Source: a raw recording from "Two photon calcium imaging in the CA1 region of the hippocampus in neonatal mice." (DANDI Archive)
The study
The authors image calcium in hippocampal area CA1 of unanaesthetised, head-fixed mouse pups aged 5 to 12 days, in most sessions recording spontaneous movements at the same time. They ask how the activity of pyramidal cells and inhibitory interneurons relates to the pup's own movements, and whether this changes with age.

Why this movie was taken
It is one recording of many in that collection, not chosen for what it shows, and may be uneventful. It shows spontaneous activity in the CA1 pyramidal cell layer of a wild-type pup at postnatal day 9. One grey panel shows two-photon fluorescence of GCaMP6s (brighter when calcium rises), virally expressed in both pyramidal cells and interneurons; no marker separates them. The excerpt runs 0 to 59.43 s in 169 frames, each the average of 3 raw frames (about 0.35 s per frame), so faster changes are blurred. Pixels are nominally 1 µm after 2x enlargement. Unclassified movements were recorded at 7.8-12.9 and 36.0-40.1 s; the animal's body is not shown. The authors motion-corrected the data, but body movements can still shift the focal plane. Edges are trimmed, smoothing is slight, contrast is fixed, bleaching is uncorrected, and the view may be rotated or mirrored.

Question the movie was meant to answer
Does CA1 fluorescence change over this minute, where, and is any change related in time to the recorded movements?

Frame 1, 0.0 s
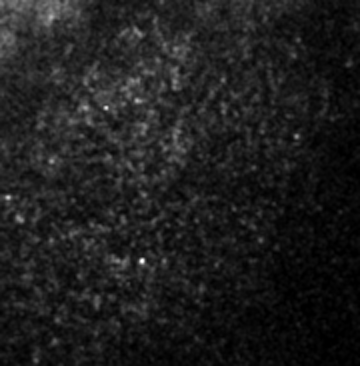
The CA1 pyramidal layer is a dense sheet of excitatory cell bodies, with interneurons scattered among them to restrain and time their firing. At postnatal day 9 this circuit is still being wired. In other work on newborn rodents, twitches and startles send sensory feedback through the entorhinal cortex and trigger bursts in CA1, a coupling that weakens or even reverses as perisomatic inhibition matures, around this age. When a neuron fires, calcium enters through voltage-gated channels and binds GCaMP6s, which brightens within a few hundred milliseconds and fades over a second or more, so clustered spikes merge into one transient. The recording asks whether such transients arise and whether they follow the pup's movements.

At this moment, before the first recorded movement, most of the layer appears to be at low calcium: somata and neuropil form a dim mottle, and no group of cell bodies stands out as filled with signal. The few compact bright spots are smaller than a typical soma and could be processes, strongly expressing structures or debris. A diffuse brighter patch at one edge is probably neuropil or out-of-focus tissue. One frame cannot separate resting expression from activity, nor pyramidal cells from interneurons.

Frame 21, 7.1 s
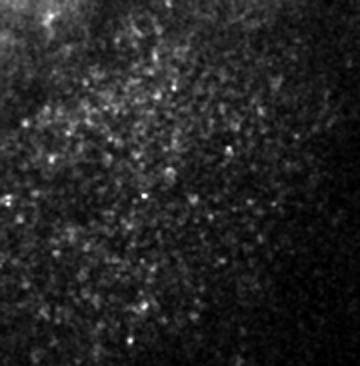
CA1 begins to ramp up about three seconds before the first recorded movement, which starts at 7.8 s. The layer stays quiet until about 4.2 s; a handful of compact sites light up at 4.6 s, about fifty are active by 6.0 s and about sixty by 7.1 s, spread across the layer. Membership turns over: several sites bright at 6.0 s have dimmed as others appear, so these neurons are recruited over seconds rather than in one synchronous burst. The diffuse signal between them, from neuropil and out-of-focus cells, climbs in parallel to about 20% above its quiet level, as expected when many cells and their processes gain calcium together.

Because this rise precedes the recorded onset, feedback from that movement cannot have started it. Internally generated input, perhaps from CA3 or entorhinal cortex, or an undetected twitch could have. Steady spots keep their positions and brightness, arguing against a large shift, although a slight change in depth could explain some of the quickest losses. Those spots probably reflect resting expression rather than firing.

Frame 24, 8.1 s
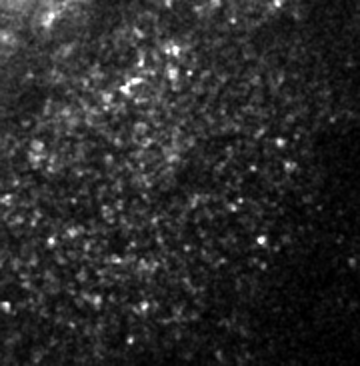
As the recorded movement begins at 7.8 s, CA1 activity climbs steeply across the layer. Active sites nearly double between 7.1 and 8.1 s, from about 60 to about 120, and the diffuse signal between cells rises with them to roughly a third above its quiet level. One small cluster shows it well: a soma-sized body starts brightening at 7.4 s, is strong by 7.8 s and stays bright, while beside it an elongated pair, perhaps adjoining somata or a soma with a proximal dendrite, is faint at 7.8 s and bright by 8.1 s. This stepwise build-up fits GCaMP6s reporting bursts of spikes. Since the climb continues a rise that started before the recorded onset, shared internal drive or a small undetected twitch is as plausible as sensory feedback, which may add to it.

Some sites bright at 7.1 s fade within a second as others join, so the active set is also changing its members. Ring-like cell outlines emerge as well, either because more cells fill with calcium or because the focal plane has shifted slightly.

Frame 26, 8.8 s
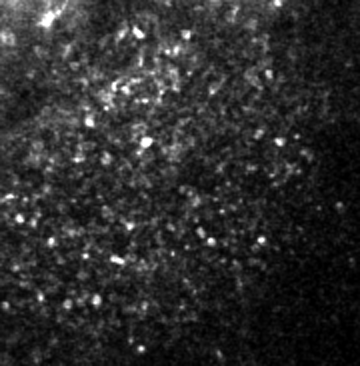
CA1 reaches a layer-wide burst within the first second of the recorded movement. About 70 new sites light up at 8.5 s, about 160 are active at 8.5 to 8.8 s, and the diffuse signal between cells stands some 45% above its quiet level almost everywhere, so neuropil and out-of-focus cells take part as well. Two soma-sized bodies next to the earlier bright cluster show the recruitment best: one emerges at 8.5 s and strengthens by 8.8 s, while the other, weak at 8.5 s, suddenly fills with signal at 8.8 s. A burst of this size just after onset is what sensory feedback through entorhinal cortex could produce, but it grows out of activity that began before the movement, so internal drive may have started it.

One member of the elongated pair keeps most of its signal to 8.8 s while the other loses over half, within the range expected of GCaMP6s. Thin processes come into view and the grain of the image changes at 8.5 s, so the tissue probably moved slightly. Some apparent recruitment may therefore be cells entering focus; brightness that persists after the movement would favour real calcium transients.

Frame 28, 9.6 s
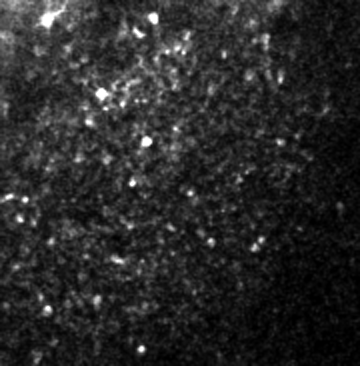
About 1.4 to 1.8 s into the recorded movement, the CA1 burst has passed its peak but still recruits new neurons. Active sites fall from about 160 at 8.8 s to about 110 at 9.6 s, and the diffuse signal between cells falls with them, from about 45% to about 30% above quiet. Against this decline a soma that was only a diffuse patch at 8.8 s, beside a group of fine processes, is bright by 9.2 s and among the brightest cells by 9.6 s. At least three other well-separated bodies also emerge at 9.2 s and persist or strengthen, while several earlier bright bodies dim in place.

These stepwise rises and graded fades fit GCaMP6s transients. About one in six of the sites seen at 8.8 s is lost in a single step, however, more than in most other intervals, so small depth shifts probably add to the turnover. Neuropil and cell bodies rising and falling together point to strong shared input to much of the layer. Sensory feedback could supply it, although the activity before the movement leaves internal drive possible.

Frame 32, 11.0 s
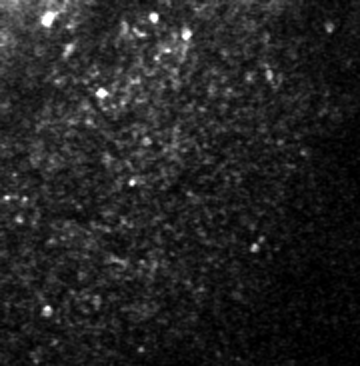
Three to four seconds into the recorded movement, more CA1 neurons are losing calcium signal than gaining it, so the burst is dying away although the movement continues. Active sites fall from about 90 at 9.9 s to about 50 at 11.0 s, and the diffuse signal between cells drops to little more than 10% above quiet. One soma near the middle of the layer, among the brightest at 9.6 s, dims in place and is faint by 11.0 s, while its neighbour beside the fine processes stays bright. The gradual fade fits GCaMP6s decaying as calcium is cleared after a burst.

Recruitment has not stopped. A soma in a group of small bright structures, which first lit up at 8.8 s, fires again by 10.3 s and stays bright, another body strengthens gradually from 9.9 s, and a distant one emerges at 10.6 to 11.0 s. Such scattered late onsets look like the tail of the population burst, perhaps curtailed by inhibition. Streaking at 11.0 s, when a normally steady spot also dims, points to tissue movement, which probably exaggerates the last dimming.

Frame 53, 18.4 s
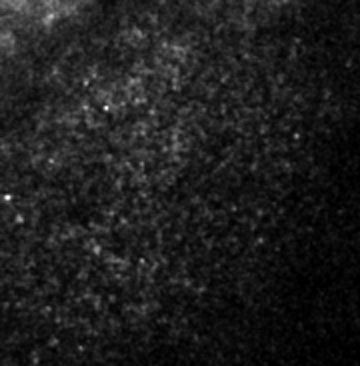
The CA1 layer returns to a mostly low-calcium state, with its active set beginning to collapse before the recorded movement ends at 12.9 s. The soma beside the fine processes is bright at 11.0 s, weaker at 12.0 s, barely visible at 13.4 s and gone by 14.9 s, while a small spot next to it persists. Two other strongly active bodies, well apart, fade more slowly, becoming faint by about 16 to 18 s. These graded losses in place fit calcium clearance and GCaMP6s decay after firing, strengthening the case that many earlier signals were real transients. A few compact bodies vanish by 12.0 s, so some loss may reflect a depth change.

Firing does not stop entirely: one body at the layer's edge brightens by 14.9 s, stays bright at 15.9 s, then fades, about two seconds after the movement. The general quieting could reflect waning input or recruited inhibition, as reported around this age, but these signals cannot distinguish them.

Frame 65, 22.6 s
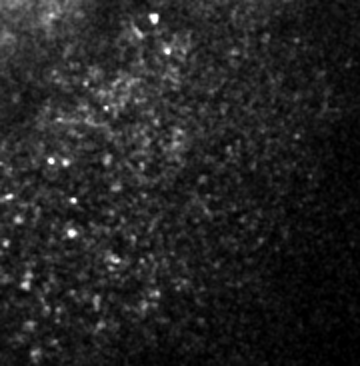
CA1 rebuilds a scattered active set with no recorded movement, about six to ten seconds after the last one ended. From near quiet at 18.4 s, about twenty sites brighten by 19.1 s, recruitment widens to about 45 by 20.9 s, and the number then holds near 50 through 22.6 s while its members keep changing. The diffuse signal between cells rises only about 15%, a third of its peak during the movement. This supports an internal drive, perhaps from CA3 or entorhinal cortex, for the earlier pre-movement rise too, though undetected twitches remain possible. In neonatal rats, early sharp waves can likewise arise without any movement (PMC10217913).

The cells take turns. One body builds from diffuse at 19.1 s to bright at 19.8 s, then fades; a signal returns at the same place at 22.6 s, most likely from the same cell. Another peaks at 21.2 s and dims in place by 22.6 s, as GCaMP6s would after a burst. Individual onsets can be abrupt, as in a soma that was silent at 22.3 s and is bright at 22.6 s, but recruitment across the layer is steady. Steady landmarks argue against a large shift, but transient processes leave small depth changes possible.

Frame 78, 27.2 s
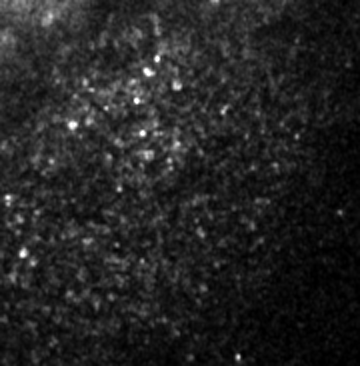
CA1 completes one bout of activity, falls nearly silent, then abruptly recruits a largely different set of neurons, with no recorded movement. The first bout peaks at 23.3 s with about 60 active sites, when a soma-sized body joined to a short chain of signal, perhaps its process, becomes one of the brightest. It stays bright at 24.1 s and is fading by 24.8 s, along with most of the active set, as expected when firing stops and calcium is cleared. By 25.8 to 26.5 s little remains beyond a few steady spots.

At 26.9 s about twenty sites appear, and at 27.2 s the number jumps to nearly sixty, over forty of them new in one step of 0.35 s. The brightest group together in one part of the layer, but others are spread across it, and the diffuse signal between cells rises as well. Steady spots hold position, so a large sideways shift is unlikely, but only persistence would exclude a brief depth change. Activity separated by near silence suggests discrete network events, probably a shared volley from CA3 or entorhinal cortex engaging different cells each time, though undetected twitches remain possible. This near-synchronous onset contrasts with the ramp that led into the movement.

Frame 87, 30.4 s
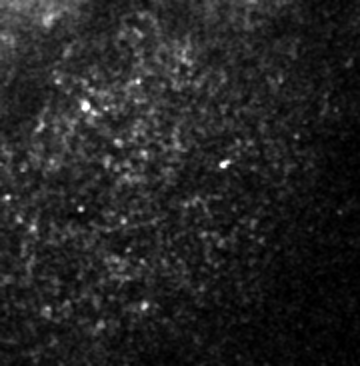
The group of CA1 neurons recruited at 27.2 s completes a shared calcium transient, and activity is handed on to other cells at an almost undiminished level, still with no recorded movement. About two thirds of the group are still bright at 27.6 s, when two more somata fill in. A third remain so at 28.3 s and a quarter at 29.0 s. This persistence and stepwise fade make a momentary depth change an unlikely sole cause and support a brief network event, probably driven by CA3 or entorhinal input, followed by calcium clearance.

The layer does not fall silent afterwards. New sites replace those that fade, so 45 to 75 are active at each moment through 30.4 s and the diffuse signal between cells stays about 20% above quiet, which suggests drive that outlasts the first volley. One soma is bright at 28.3 s; by 29.0 s it has faded and a near neighbour is the brightest cell in the layer, staying strong through 29.7 s before weakening at 30.4 s, probably after a sustained burst. A distant body brightens at 29.7 s and an elongated one by 30.1 s. A thin process newly visible at 30.4 s leaves slight refocusing possible.

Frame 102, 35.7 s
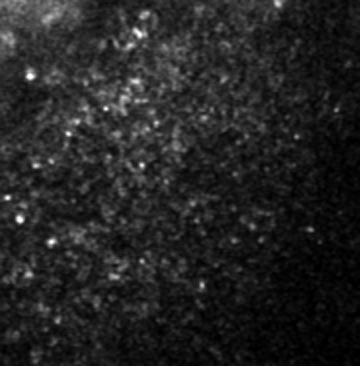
CA1 stays continuously active at a moderate level, with dozens of neurons bright in overlapping turns rather than another group event, up to just before the second recorded movement at 36.0 s. Active sites dip to about 27 at 32.5 s and climb back to about 50 by 35.7 s, while the diffuse signal between cells never returns to its quiet level. The strong soma from 30.4 s keeps fading in place and is faint by 33.3 s. Another is among the brightest cells at 31.1 s, weaker at 32.2 s and gone by 33.3 s, as expected for a brief burst followed by calcium clearance. A third is bright from 33.3 to 34.7 s, then dims, while one near the layer's edge builds from faint to very bright by 34.0 s and stays bright, probably through repeated firing.

By 35.7 s new bodies appear, and a curved cluster visible more weakly at 34.7 s strengthens. Feedback from the recorded movement cannot explain this gentle rise, but it stands out little from the ongoing turnover, so the timing alone is weak evidence for a link, and it is far shallower than the ramp before the first movement. A few steady spots argue against a large shift, though small depth changes remain possible.

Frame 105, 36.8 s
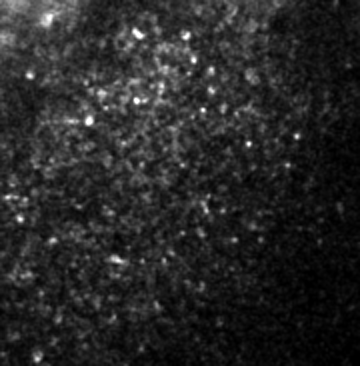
CA1 recruits new neurons within the first second of the recorded movement, at about twice the rate of the preceding turnover. About 40 new sites appear in each step at 36.4 and 36.8 s, taking the active set from about 60 to about 95, and the diffuse signal between cells rises too. One of a faint pair of sites strengthens at 36.1 s, just after the 36.0 s onset, and is still bright at 36.8 s. A nearby soma, barely visible at 36.1 s, fills in by 36.4 s and becomes one of the brightest cells, with a thin line beside it that may be a process. Several others join at 36.4 to 36.8 s, mostly in the same part of the layer, while the curved cluster seen before onset fades.

Stepwise rises that persist fit GCaMP6s reporting spike bursts. The timing is compatible with early sensory feedback, probably relayed through entorhinal cortex, and more sites are now active than at any time since the first movement. The volley at 27.2 s had no recorded movement, so coincidence remains possible. A branched thin process emerging at 36.4 s suggests some depth shift, so cells appearing only at 36.8 s are less secure.

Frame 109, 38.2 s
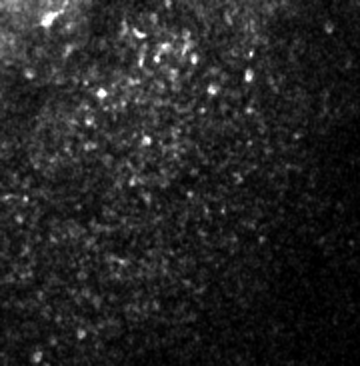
CA1 peaks about 1.1 s into the recorded movement and brings back many of the neurons that were active during the first one. At 37.1 s about 100 sites are active and the diffuse signal between cells is some 30% above quiet; both then fall through 38.2 s. Two well-separated somata fill in together at 37.1 s, and they are the same two that filled in at 8.8 and 9.2 s, one to one and a half seconds into the first movement. One now shows as a ring, as expected when GCaMP6s is excluded from the nucleus, which supports a cell body. Both stay bright through 38.2 s, and two further bodies build more gradually.

Of about 70 sites strongly active one to three seconds into this movement, about half were also active at the same stage of the first, nearly three times the number expected by chance. That repeat, which unrelated bouts do not show, favours a movement-related drive such as sensory feedback. A repeated depth shift could contribute: elongated structures emerge from 37.5 s and a steady spot dims to about half. However, sites that also fired at other times, and so are normally in focus, repeat just as strongly.

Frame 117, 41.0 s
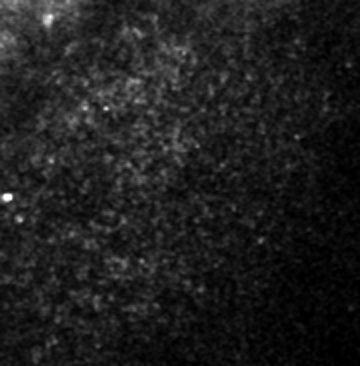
CA1 falls back to low calcium while the recorded movement is still under way, as it did in the first movement. Active sites drop from about 60 at 38.6 s to about 30 at 39.3 s and about ten at 40.0 s, before the movement ends at 40.1 s. The two somata that fired in both movements fade in place over several steps, one losing most of its signal by 39.3 s and the other by 40.0 s, as expected when firing stops and calcium is cleared. The image grain changes and a normally steady spot stays dim until about 39.3 s, so tissue displacement is largest here and may hasten some of the losses. Repeated early quieting suggests a transient drive or recruited inhibition, but the bout without movement also ended in near silence.

One elongated structure strengthens to 39.3 s and then fades gradually, making calcium entry into a process or elongated soma likelier than refocusing alone there. Against the general decline, a body at the layer's edge recovers to its resting level by about 39 s, then jumps at 40.7 s to become the brightest at 41.0 s. It is the same body that fired about two seconds after the first movement ended, so its activity follows the end of both movements.

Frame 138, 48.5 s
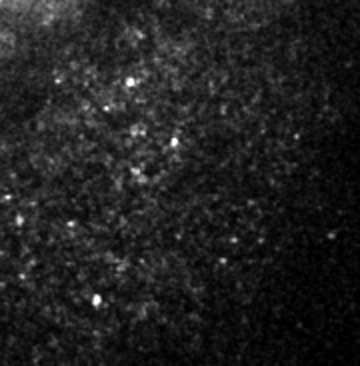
CA1 stays nearly silent for about four seconds after the second movement, then launches another widespread bout with no recorded movement. The edge body is the exception: it stays very bright through 44.6 s and is much weaker by 46.0 s. Such a long plateau suggests repeated firing or slow calcium clearance, and cannot identify it as an interneuron.

Between 44.6 and 46.0 s many scattered neurons brighten, and the active set then shifts. One soma is bright at 46.0 s, stronger at 47.4 s and mostly faded by 48.5 s. A neighbour builds from a diffuse patch to one of the brightest cells over the same period, and a distant body, weak at 47.4 s, also fills in by 48.5 s. These staggered rises fit an internally driven bout, probably from CA3 or entorhinal input, like the one after the first movement, though undetected twitches remain possible. Steady spots argue against a large shift, but a thin process visible at 46.0 s fades afterwards, so slight refocusing may add to the abrupt onset.

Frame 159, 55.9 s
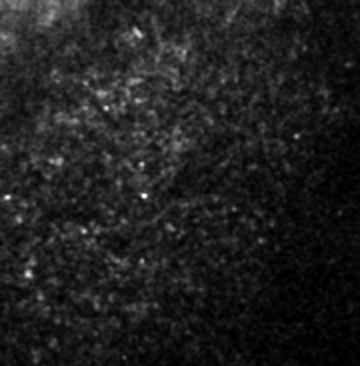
CA1 finishes the bout and falls quiet, then runs through another of similar size, more than ten seconds after the last recorded movement. Three well-separated somata that were bright at 48.5 s are clearly weaker in place at 49.5 s and nearly gone by 50.9 s, as expected when firing stops and calcium is cleared. Recruitment resumes from about 51.6 s and peaks at 53.1 s with about 60 active sites, then wanes to about 20 by 55.9 s. Two distant bodies are bright together at 52.4 s and partly faded in place by 53.4 s, as activity passes to others. By 54.5 s a soma near the layer's edge has filled in from a diffuse patch, and another site strengthens from a faint spot; both have dimmed by 55.9 s.

This fourth onset since the first movement without a recorded one, after 19.1, 27.2 and 44.6 s, reinforces the case that CA1 can generate bouts from internal drive, probably from CA3 or entorhinal cortex. It is about half the size of the activity during the second movement. Long, thin processes emerging at 55.9 s suggest slight refocusing, so the newest compact spot is insecure, although steady spots hold position.

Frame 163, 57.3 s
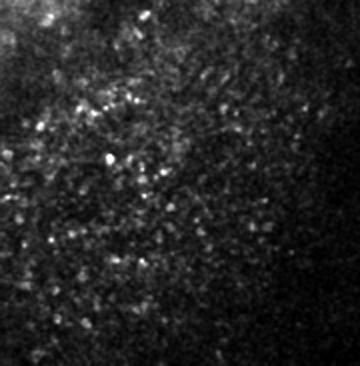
CA1 launches another widespread bout about 16 s after the last recorded movement ended, recruiting neurons step by step. Active sites grow from about 20 at 55.9 s to about 90 at 57.3 s, and the diffuse signal between cells rises by over 20%. One soma shows this best: only a faint patch at 56.2 s, it is bright by 56.6 s and keeps strengthening to become the brightest cell at 57.3 s, as GCaMP6s would while spikes accumulate. Several compact sites along a short chain, perhaps small somata or parts of a process, also brighten by 56.6 s and persist. Another body joins at 57.0 s and two more near the chain at 57.3 s, while scattered cells elsewhere brighten over the same period.

This staggered spread suggests activity building through the network, probably from CA3 or entorhinal input, rather than one synchronous volley like 27.2 s. It resembles the ramp before the first movement and shows again that widespread activity needs no recorded movement, although undetected twitches remain possible. The cells it recruits are not the set shared by the two movements. The long processes seen at 55.9 s are lost by 56.2 s, so focus probably shifted slightly; bodies appearing only at 57.3 s are less secure than those that persist.

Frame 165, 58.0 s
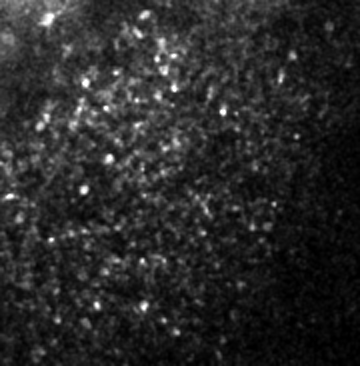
CA1 continues to build this bout into the largest since the first movement, adding new neurons faster than the early ones fade, still with no recorded movement. Active sites rise from about 90 at 57.3 s to about 115 at 58.0 s, and the diffuse signal between cells climbs with them to more than 30% above quiet. Three separate somata show the recruitment best: one not far from the leading soma and two deeper in the field are faint or diffuse at 57.3 s, stronger at 57.7 s and among the brightest cells at 58.0 s, as GCaMP6s would rise during a spike burst. The leading soma has passed its peak but stays bright, in keeping with slow calcium clearance.

A further group near the chain appears mostly at 58.0 s, although two of its members were already emerging at 57.7 s. That could be a local wave of shared input, but the chain breaks up over the same 0.7 s, near the fast end of the decays in this recording, and a branched process emerges elsewhere. Slight refocusing may therefore add to this turnover, so the stepwise somata are the firmer evidence for an internally driven bout, though an undetected twitch remains possible.

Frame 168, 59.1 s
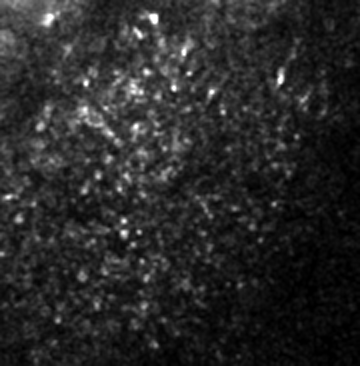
CA1 holds the bout at its peak and then lets it begin to decline, as the neurons that were brightest fade and others replace them, with no recorded movement. About 115 sites are active at 58.4 to 58.7 s, with the diffuse signal between cells about 40% above quiet, and about 100 remain at 59.1 s as fewer new ones appear. Several well-separated somata that were among the brightest at 58.0 s dim in place over successive steps and are weak by 59.1 s, as expected when firing stops and calcium is cleared. Meanwhile one soma deeper in the field first brightens at 58.4 s and stays bright, and a close neighbour joins only at 59.1 s.

A ring-like outline with a thick, tapering process emerges at 58.4 s and persists. It could be a neuron whose soma and dendrite are filling with calcium, or one brought into focus, since other outlines and processes also appear; its shape alone cannot identify an interneuron.

This bout exceeds the activity during the second movement but not the first, so the size of a bout alone does not mark movement. The cells shared by the two movements were not re-engaged as a set here, which leaves a movement-related component possible.

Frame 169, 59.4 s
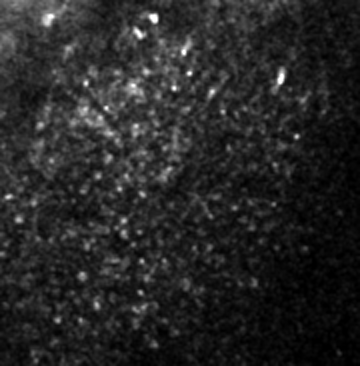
CA1 ends the recording with its latest bout apparently subsiding but not finished. Active sites fall from about 100 at 59.1 s to about 80 at 59.4 s, and the diffuse signal between cells is still over a quarter above its quiet level. Two adjacent somata deeper in the field, bright at 59.1 s, dim together in place, which could be the start of calcium clearance after a burst, although one step cannot establish a decay. A few compact spots strengthen elsewhere, too briefly to count as new transients, and an elongated body toward the layer's edge stays very bright.

The ring-like outline and its tapering process lose definition within 0.35 s, while fine processes emerge in other places and bright landmarks hold position. GCaMP6s rarely decays that fast, so slight refocusing now better explains that structure's appearance than calcium filling, and it may exaggerate the somatic dimming too.

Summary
CA1 neurons show spike bursts as GCaMP6s transients, because calcium enters during firing and is then cleared; bright sites here typically halve in about a second. Activity came in bouts that also raised the diffuse signal between cells (neuropil and out-of-focus cells). From a quiet start, activity ramped up from 4.6 s, three seconds before the first movement, and peaked at 8.5-8.8 s with about 160 active sites and diffuse signal some 45% above quiet. It was near quiet by 13 s. A staggered bout followed at 19.1-24.1 s, then near silence, then a sudden volley at 27.2 s (nearly sixty sites, over forty new in 0.35 s) that passed into continuous moderate activity up to the second movement. That movement brought a peak of about 100 sites at 37.1 s, over before it ended. Moderate bouts peaked near 47 and 53 s, and a large one (about 115 sites) built from 56.2 s and was subsiding at the end. Graded rises and fades in place support real transients; small tissue shifts, clearest at 8.5-11 and 37-40 s, add some turnover.

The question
Yes, CA1 fluorescence changes, across the whole layer, in soma-sized bodies and in the diffuse signal between them. Both movements coincided with a peak about 1 s after onset, which then declined before the movement ended. Many of the same cells were active one to three seconds into each: 36 of 69 sites, against about 13 expected by chance, a repeat seen between no other bouts. This favours a movement-related component, such as sensory feedback, known to trigger early sharp waves in neonatal rats (PMC10217913). Movement is not required, however: bouts at 19.1, 27.2, 44.6, 52.4 and 56.2 s had none recorded, the last larger than the second movement's peak, and the first movement's rise began before its recorded onset. Another pup of the same age in this collection also ramped up about three seconds before a movement. With two movements and slight focal shifts during both, the link is suggestive, not proven.

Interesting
1. Two movements 28 s apart re-engaged a shared set of cells, absent as a set from bouts without movement. It could be a feedback-driven assembly, or the same depth coming into focus each time. Sites also active at other times repeat just as strongly (20 shared, about 5 expected), so I favour an assembly with moderate confidence. Many movements imaged with a calcium-independent marker would test it.

2. One body at the layer's edge fired in the wake of both movements, at 14.5-17 s and 40.7-45.6 s, when the rest of the layer was near silent, and showed no similar plateau elsewhere. It may belong to the circuit that quiets CA1, perhaps an interneuron, or be a cell released from inhibition. I am sure of the timing and unsure of its identity. An interneuron marker would test it.

3. Activity ramped for three seconds before the first recorded onset. Internal drive, arousal or movements too small to be scored could explain this. Confidence in the ramp is high, in its cause low; muscle recordings aligned to calcium would separate these.

